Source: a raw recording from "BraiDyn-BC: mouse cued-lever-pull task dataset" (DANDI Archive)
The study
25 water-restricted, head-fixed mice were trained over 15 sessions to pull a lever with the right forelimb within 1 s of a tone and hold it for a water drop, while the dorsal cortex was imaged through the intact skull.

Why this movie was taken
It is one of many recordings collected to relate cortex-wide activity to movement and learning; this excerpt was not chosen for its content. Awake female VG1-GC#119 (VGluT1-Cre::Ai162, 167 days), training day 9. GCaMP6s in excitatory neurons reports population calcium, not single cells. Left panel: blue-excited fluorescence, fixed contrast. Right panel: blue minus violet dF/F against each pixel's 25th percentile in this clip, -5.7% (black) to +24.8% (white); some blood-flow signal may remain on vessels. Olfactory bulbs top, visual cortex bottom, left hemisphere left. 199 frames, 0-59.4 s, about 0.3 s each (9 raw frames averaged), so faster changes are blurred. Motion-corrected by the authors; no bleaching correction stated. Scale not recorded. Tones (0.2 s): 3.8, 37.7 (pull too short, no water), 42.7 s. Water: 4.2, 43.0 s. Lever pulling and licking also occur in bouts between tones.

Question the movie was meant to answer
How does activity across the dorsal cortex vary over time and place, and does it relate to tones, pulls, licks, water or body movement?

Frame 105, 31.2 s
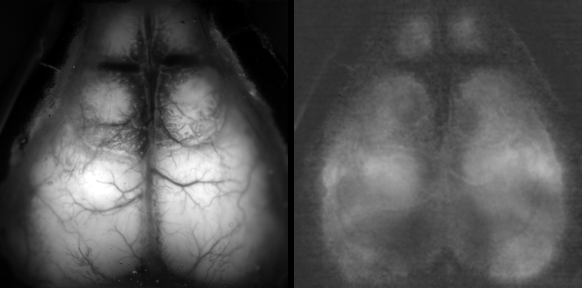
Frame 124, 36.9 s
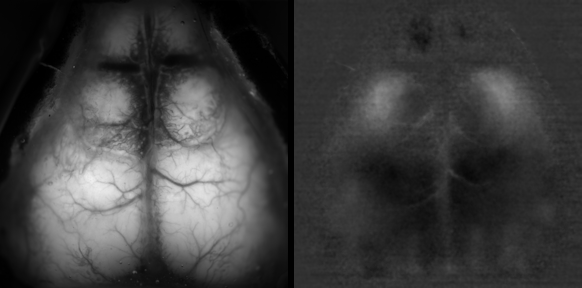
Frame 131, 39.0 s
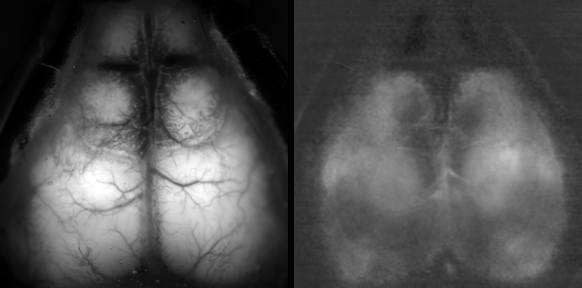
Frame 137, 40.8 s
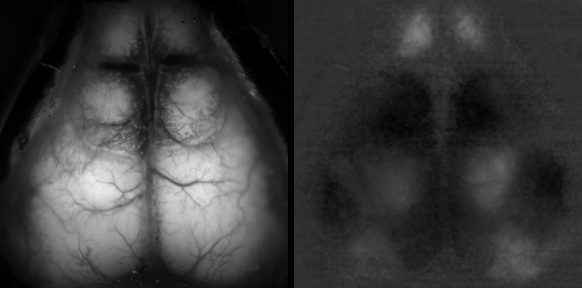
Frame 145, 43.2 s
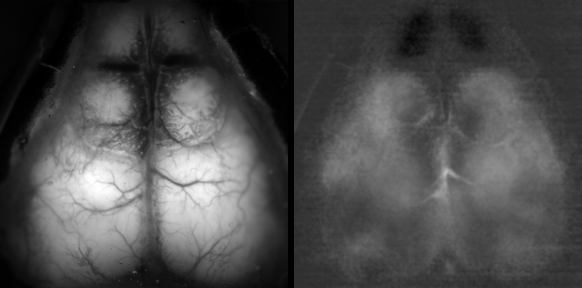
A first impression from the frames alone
Paired lateral frontal activation without a recorded action, before and again after a tone. At 36.9 s two lateral frontal foci are active while central cortex is below baseline, nearly the inverse of 33.9 s. The foci fade at 37.2 s, and the notes report a second surge at 37.8-38.1 s before the pull and lick at 38.5 s. The first surge precedes the 37.7 s tone. In other mice anterolateral motor cortex is active while licks are planned, so this could be a plan formed, dropped and reissued, or timed anticipation. The pull it precedes is the one that failed. Midline and branch vessels are bright at 36.9-37.2 s, as they often are around movement, so an unrecorded jaw, tongue or posture movement is a real alternative.

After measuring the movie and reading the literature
Frontal surges around a tone recur at rest
Twice within two seconds, a patch at the front-side of each half of a mouse's brain lit up while the central movement cortex stayed low, once before and once after a tone, but a closely matching pattern appeared at least six times in one minute when the same mouse had no tones or water, so it need not be a plan for the task; what causes it is untested.

What could not be tested comes first: no face video, violet channel or full session was available, so the cause of these surges is open.

The observation is real. At 36.6-37.2 s and again at 37.8-38.4 s a patch of lateral frontal cortex on both sides rose to about 9% and then 12% dF/F while central sensorimotor cortex stayed low. They hold the four largest frontal-over-central values of 199 frames. No lever or lick event was recorded until 38.5 s; the tone fell in the trough frame between them. Motion is negligible and the rise is present in blue light with little inferred violet change. Averaging cannot create it but hides its exact order against the tone. Central cortex was not unusually suppressed: it was at the 9th and 17th percentile of the clip, partly through violet subtraction.

The proposed meaning, a plan dropped and reissued or tone anticipation, is not supported. In the same mouse at rest, without tones or water, 16 frontal runs occurred in a minute, 6 matching the map at r>=0.75 (best 0.94) and 13 at r>=0.6. Two matched peaks there are 1.2 s apart, as here, so a second surge needs no tone. Over 22 tones in five task movies, 4 had a surge in the preceding 1.2 s, about 3.9 expected from random quiet windows. The main clip's other 2 tones had none, after similar pull-free waits.

Several measurements go the other way. Both matched runs in the main clip lie by the tone and were followed by an action within 2 s (2/2, base 0.65). Pre-tone events were 1 of 3 in this clip and 1 of 3 in #109, above their own nulls. Matched rest runs were followed by action within 2 s in 4 of 6 (base 0.47), though 2 of 6 within 1.5 s (base 0.39). Only 2 of 5 other movies show the map at r>=0.75; the same mouse's day-15 task clip does not. I had suspected a regular pace and a link to quiet periods; neither held.

My reading, inferred, is that this mouse has a recurring lateral-frontal pattern that here fell around a tone; small mouth movements may drive it, and the second surge may include ordinary lick preparation. It is claimed for this mouse, with a likely parallel in #48 only.

The source paper does not report it in the passages read. Focal ALM activity in still mice before licking is published (PMC8285666), and a preprint abstract links a rest mode to cued pulls. What is left is a single-trial pre-tone example and its recurrence at rest: a modest lead.

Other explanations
Not mutually exclusive; the first is a possible cause of the best explanation. 
1. Undetected orofacial movement drives each surge; about 45%; untested. For: the region's mouth/tongue field (PMC10255067). Neutral or against: load sensor 0.1 of average at 36-38 s, but it may miss the jaw. 
2. Tone anticipation; about 10%. For: tones come 3.3-3.7 s after the last pull, partly predictable from the ITI rule; 1/3 pre-tone here against null 0.09. Against: the other 2 of 3 tones had LF -1.7 and -3.9% beforehand; 4 of 22 tones pooled, about 3.9 expected. 
3. Plan formed, dropped, reissued; about 15% for the first surge. For: pull gaps are often about 3 s, so a self-paced pull was due near 37.3 s (inference); an action followed within 2 s. Against: same map at rest, with no clear excess of action; one instance. 
4. Second surge is ordinary tone-to-lick preparation; about 40%; n=1. The other 2 tones had pulls 0.2-0.4 s later, too fast to compare at 0.3 s per frame. 
5. After-effect of strong movement at 32-34 s (body 3.7); about 15%. 
6. Haemodynamic, motion or display artefact; below 5%.

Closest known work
Nearest: PMC8285666 (opened, passages). In delay trials without jaw movement, wide-field calcium activity becomes localised to ALM; orofacial sensorimotor cortex is transiently suppressed. Same: focal ALM-like signal in a still animal before licking. Differs: cued delay, averaged, left hemisphere. What is left as new is only the single-trial, bilateral version before a tone and its recurrence at rest in the same mouse. 
PMC9671502 (opened, passages): self-initiated lever pulls are preceded for seconds by cortex-wide signals; limb cortex most informative. Differs: no such frontal pattern in the passages read. 
PMC7332290 (opened, passages): ALM GCaMP tied to licking and oral/body movement. 
PMC10255067 (opened, passages): ALM mouth field recorded during spontaneous licking and forelimb movement (electrophysiology). 
PMC13738511 / PMC13746218 (opened, only the abstract available): a rotational mode found at rest predicts whether a cue evokes a lever pull; close in idea, spatial pattern not seen. 
PMC5328594 (abstract only, not opened): spontaneous mesoscale motifs in awake mice.

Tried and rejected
Motion (at most 0.04 px), repeated frames, blood-flow artefact at LF: rejected. Dropped from my own reading after checking: (a) a regular 1-2 s pace; map-matched rest peaks are 0.6-9.6 s apart, and the earlier interval list used all LF peaks without map matching; (b) a link to quiet periods; body movement does not differ from control frames; (c) 'none followed by action' in #48 as evidence; 0/10 within 1.5 s against base 0.14 is weak, and it is 1/10 within 2 s. LF lead before bouts: LF-minus-central is above a circular-shift null in four task movies, but that null includes active periods with high central signal, so not counted. ROIs and template in other mice were placed by eye without registration, so cross-mouse r is likely underestimated; the 5% and 3% thresholds were chosen after seeing the event (checked at 4, 6 and 8%).

